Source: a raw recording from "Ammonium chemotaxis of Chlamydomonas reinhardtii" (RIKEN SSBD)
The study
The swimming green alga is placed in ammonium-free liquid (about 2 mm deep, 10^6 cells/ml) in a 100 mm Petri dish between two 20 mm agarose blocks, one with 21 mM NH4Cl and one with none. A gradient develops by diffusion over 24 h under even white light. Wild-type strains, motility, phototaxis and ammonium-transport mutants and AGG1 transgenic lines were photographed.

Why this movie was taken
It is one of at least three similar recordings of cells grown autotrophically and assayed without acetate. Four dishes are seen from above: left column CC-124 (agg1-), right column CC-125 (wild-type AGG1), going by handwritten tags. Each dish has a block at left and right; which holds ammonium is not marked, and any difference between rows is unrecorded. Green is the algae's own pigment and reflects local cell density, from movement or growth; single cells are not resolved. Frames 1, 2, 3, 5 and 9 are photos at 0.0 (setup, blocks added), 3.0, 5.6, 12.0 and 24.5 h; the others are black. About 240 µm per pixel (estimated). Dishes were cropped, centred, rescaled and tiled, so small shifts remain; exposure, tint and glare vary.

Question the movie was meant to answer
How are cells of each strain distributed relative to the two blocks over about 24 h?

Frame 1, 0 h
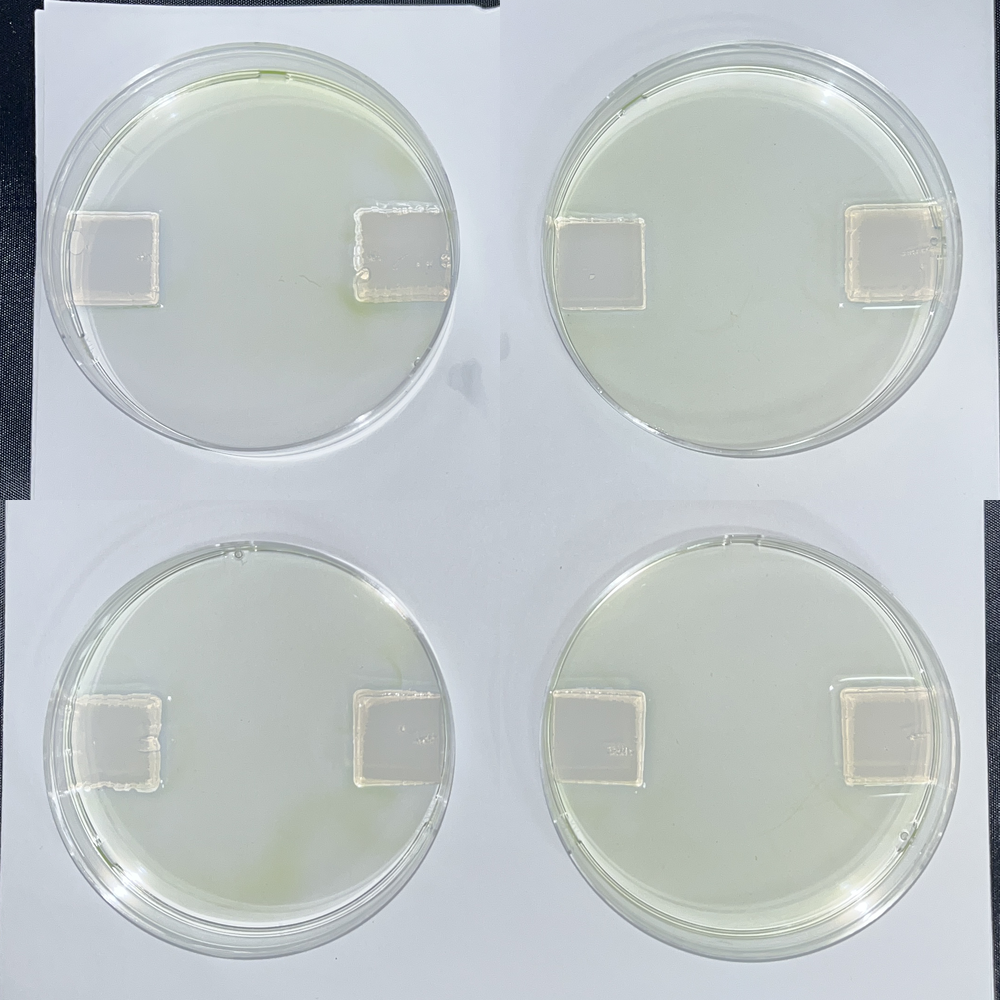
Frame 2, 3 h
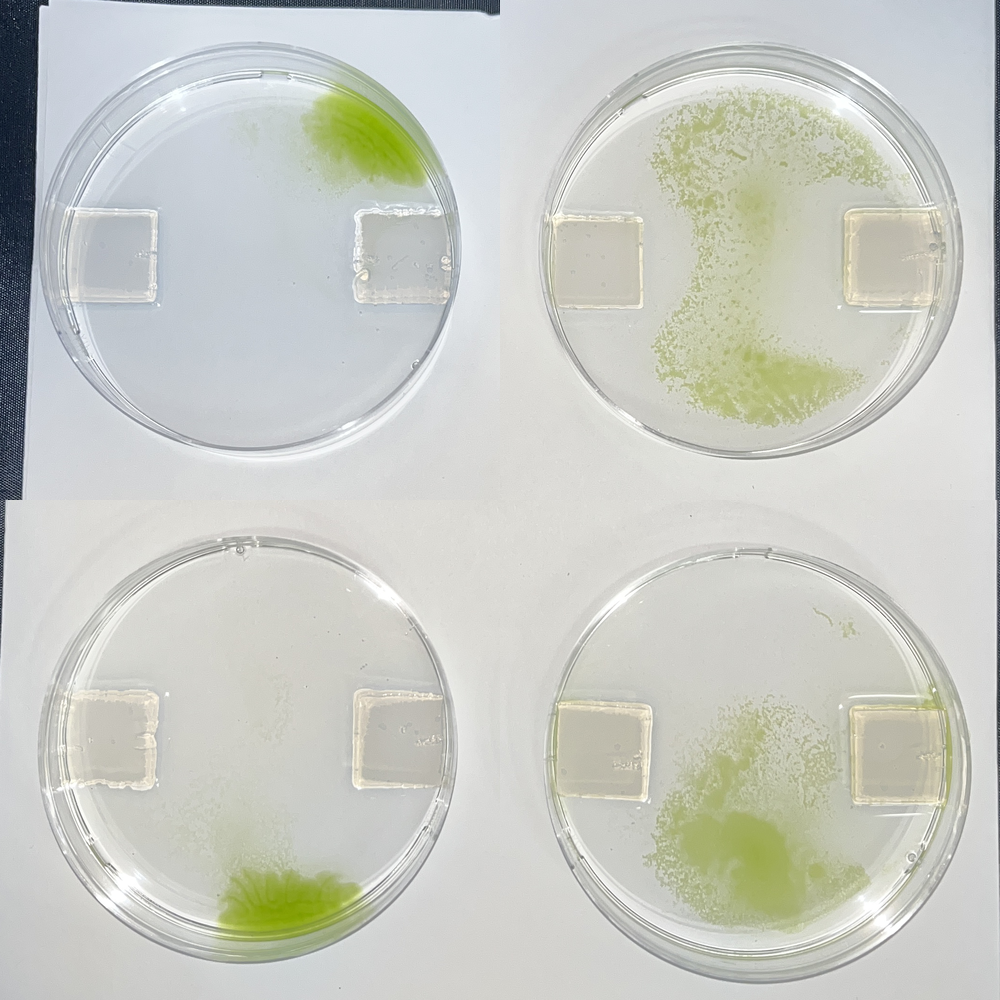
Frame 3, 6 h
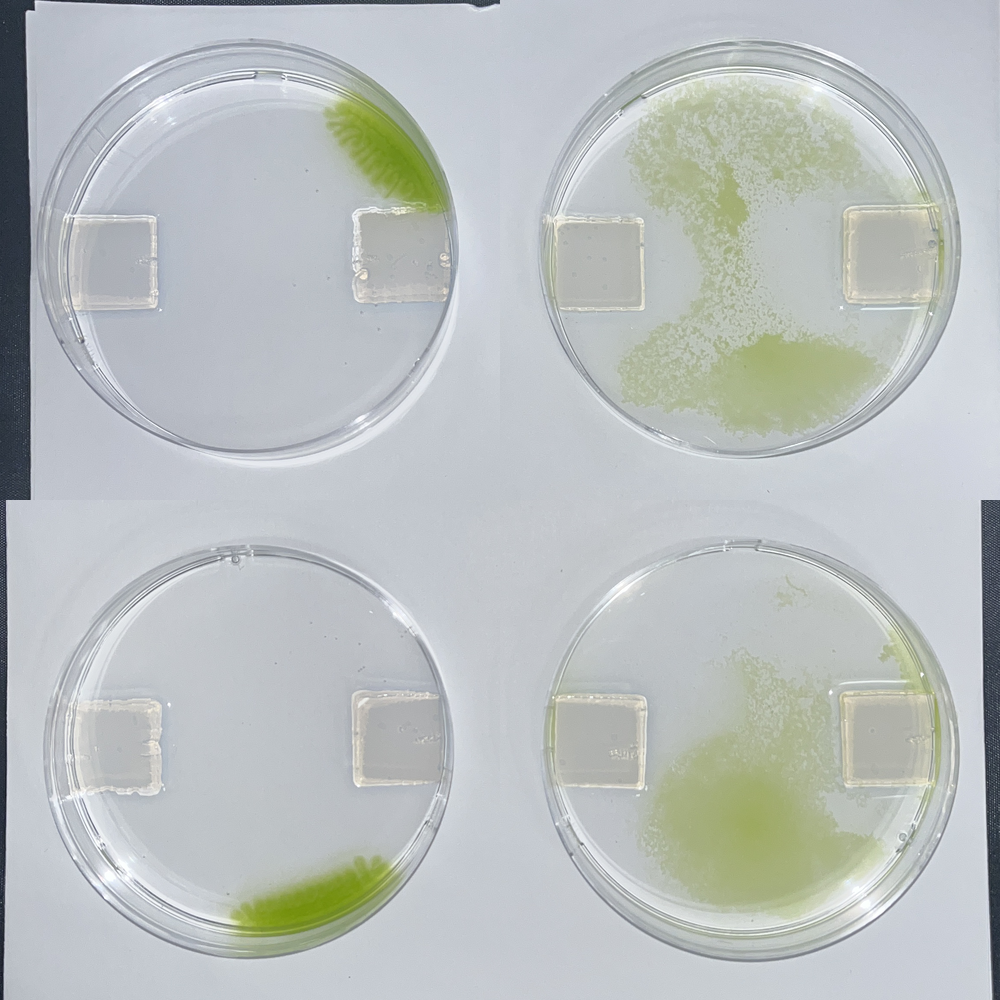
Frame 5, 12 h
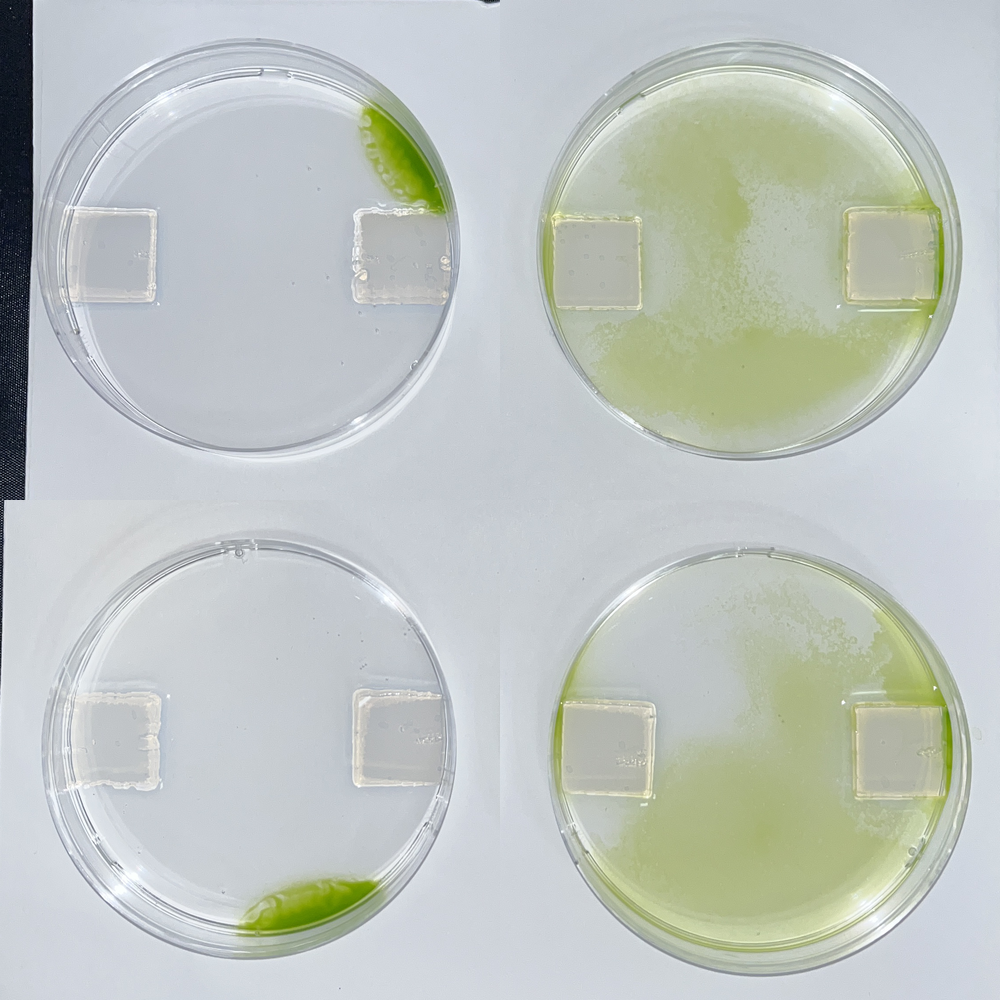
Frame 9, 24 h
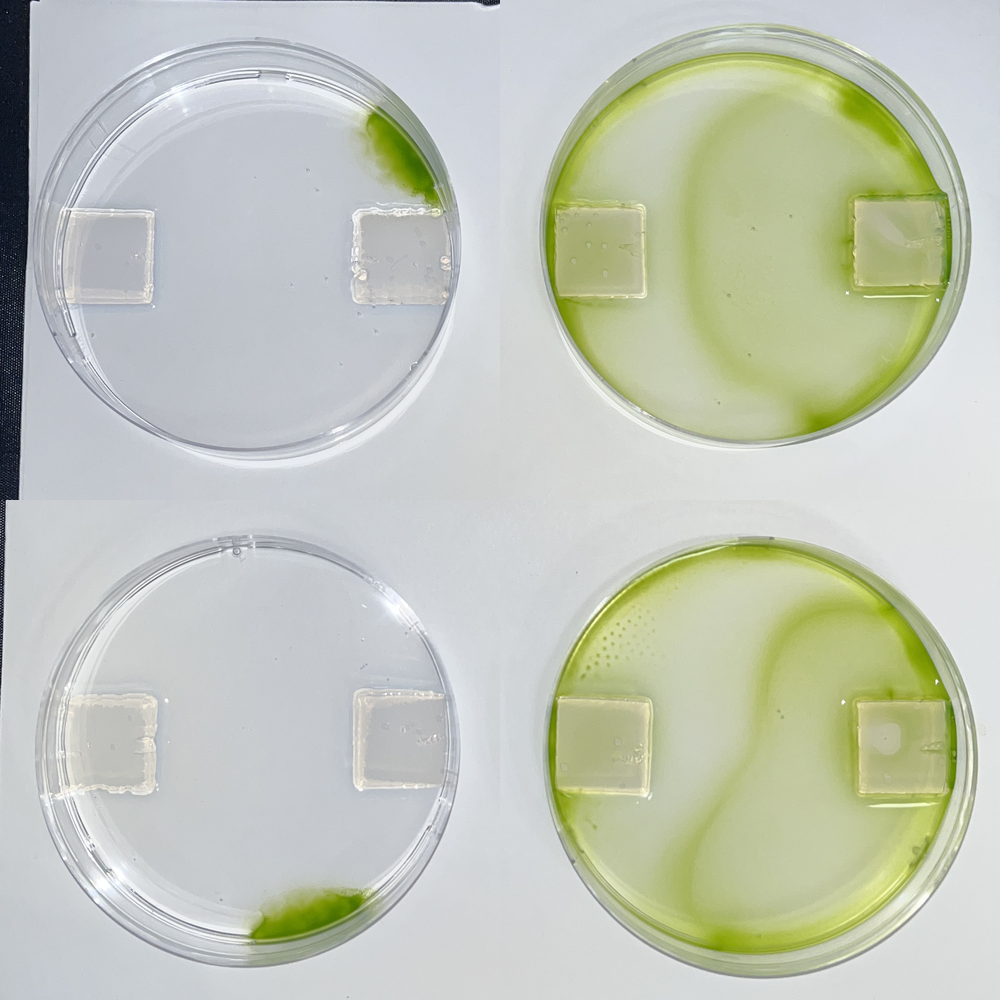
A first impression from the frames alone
CC-125 cells form one narrow, continuous wall-to-wall front that splits each dish into two domains. Seen: at 24 h each CC-125 dish holds one smooth dense band. In the upper dish it is an arc around the right block. In the lower dish it is an S running from the wall above the right block to the bottom wall. Both bands end in dense wall accumulations, and neither exists at 12 h. Known: motile cells that consume an attractant, or that accumulate at a preferred oxygen, CO2 or pH level, can form travelling or stationary bands, whereas diffusion alone gives smooth gradients. Inference: dense CC-125 may sharpen a chemical boundary by its own uptake and photosynthesis, so the front could be self-generated rather than a readout of the imposed ammonium gradient. The S shape does not match a simple contour around one source. The front may instead inherit part of the old cloud's edge, or mark where two bioconvection or light-driven flows meet. Repeats are reported to show a similar front in only one of four CC-125 dishes, which suggests threshold behaviour.

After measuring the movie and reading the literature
Green algae draw a line across the dish
After a day between two gel blocks, swimming green algae had gathered into one smooth line about 6-8 mm wide in 3 of 6 dishes of one strain, with denser water on the right-hand block's side of the line; what makes the line is not known.

No chemistry or flow was measured, the ammonium block is unmarked, and nothing was photographed between 12 and 24 h. The cause of the structure described here, and whether it travels, are therefore untested.

What is seen is clear. At 24 h both CC-125 dishes contain one smooth crest of cells crossing the open water and running into dense wall patches, an arc in the upper dish and an S in the lower. It is about 6.5 mm wide and greener than both sides at every sampled position, in each raw colour channel as well as in their ratio. At 12 h there are only ragged clouds. These are single photos, cropped and rescaled; that could displace a line but not make one.

It is not universal. Over three movies 3 of 6 CC-125 dishes have a front, and the third is shorter and ends on the right block. None of 6 CC-124 dishes shows one, but four of those have almost no cells left in open water, so strain is not tested. Nor is a growth threshold shown: 3 of the 4 strongly greened CC-125 dishes have fronts, but interior greenness does not separate dishes with a front (0.240-0.306) from those without (0.110, 0.213, 0.339).

In 3 of 3 fronts the denser water is on the right-block side, and in 4 of 4 strongly greened CC-125 dishes cells are denser at the right block's face. I infer that the right block is the source and favour, at about 45%, a chemical boundary of its zone. The upper arc, 28-38 mm from the block, fits; the S, at 20-47 mm, does not fit a simple contour. Converging flow remains a strong rival: plume dots lie beyond two of the three fronts. A displaced remnant of the 12 h cloud edge is also open. The front lies mostly inside the former cloud and no closer to its edge than rotated copies, but a 3 mm alignment error is enough to alter that result in two of three dishes.

The self-generated front proposed by the first reader is neither supported nor excluded. The nearest paper, PMC10319813, reports no obvious migratory response under these conditions and argues against uptake-driven migration from an amt4 mutant. It describes no front in the parts I read; its Supplementary Fig. S6, probably these photos, I could not view. Bacteria make such bands by consumption. What is left as new is the line itself. Decisive tests: 10-minute imaging from 12 to 24 h, flow tracers, pH and ammonium across the crest, and two-blank-block dishes.

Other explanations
1) Flow convergence (bioconvection, solute-driven or evaporation-driven flow), about 30%. For: S shape, joins to wall accumulations, plume dots beyond 2 of 3 fronts. The paper's statement that ammonium crossed about half the dish in 3 h is faster than my free-diffusion estimate of roughly 1 cm; the paper itself fits Fickian transport. Against: no roll texture along the crest. Flow not measured.

2) Displaced remnant of the 12 h cloud edge, about 15% (raised from my first draft). The 24 h path lies 78-93% inside the cloud, a median 5.3-6.8 mm from its edge; 99%, 25% and 45% of rotated or mirrored paths fit as well. But a +/-3 mm alignment error matters: with the best of nine shifts, 81%, 2% and 6% of nulls fit as well at the standard threshold (10%, 43%, 1% at a higher one). Choosing the best shift favours a match, so this is not evidence for inheritance, but the test does not reject it, especially for the S and the 6_8 front. Not decided.

3) Uneven light or phototaxis, about 8%. For: strong wall accumulation. Against: two dishes in one photo have different shapes. Light was not mapped.

4) Photographic or processing artefact, below 2%. The tiles are single photos, cropped, centred and rescaled, not averages or projections; that can shift a line by millimetres but not create a crest seen in each raw colour channel.

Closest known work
Nearest: PMC10319813 (opened, most of it read). Same assay and strains, probably the same photos. It reports clusters moving to the source and a null result without acetate, and argues against uptake-driven migration. Left as new: the smooth late line in 3 of 6 CC-125 dishes, its shape and its denser right-block side; no mechanism.
PMC11621555 (opened, keyword passages): CC-125 accumulation at an ammonium source in lanes, peak slope near 6 h; no crest in the passages I read.
PMC5988668 (opened, keyword passages): E. coli bands following gradients made by their own consumption; different organism, and travel is shown there but not here.
PMC10063821 (opened, keyword passages): Euglena localized bioconvection under uniform light from below; relevant to the flow rival.
PMC8536744, PMC6525433 (abstracts only): inoculum-dependent bacterial travelling bands; aerotactic bands.

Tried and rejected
- First ridge trace followed the wall; redone with wall masked.
- Growth threshold: not supported. Whole-dish means suggested it but interior-only means do not separate dishes cleanly (0.213 without, 0.240 with, 0.339 without).
- Cloud-edge inheritance: my first rejection was too strong; sensitive to alignment, now undecided.
- Automatic ridge length as a strain or repeat test: rejected.
- Whole-dish greenness in CC-124: unreliable where patches are dense and saturated.
- Acetate companion movie: not openable. Last search refused, quota used.

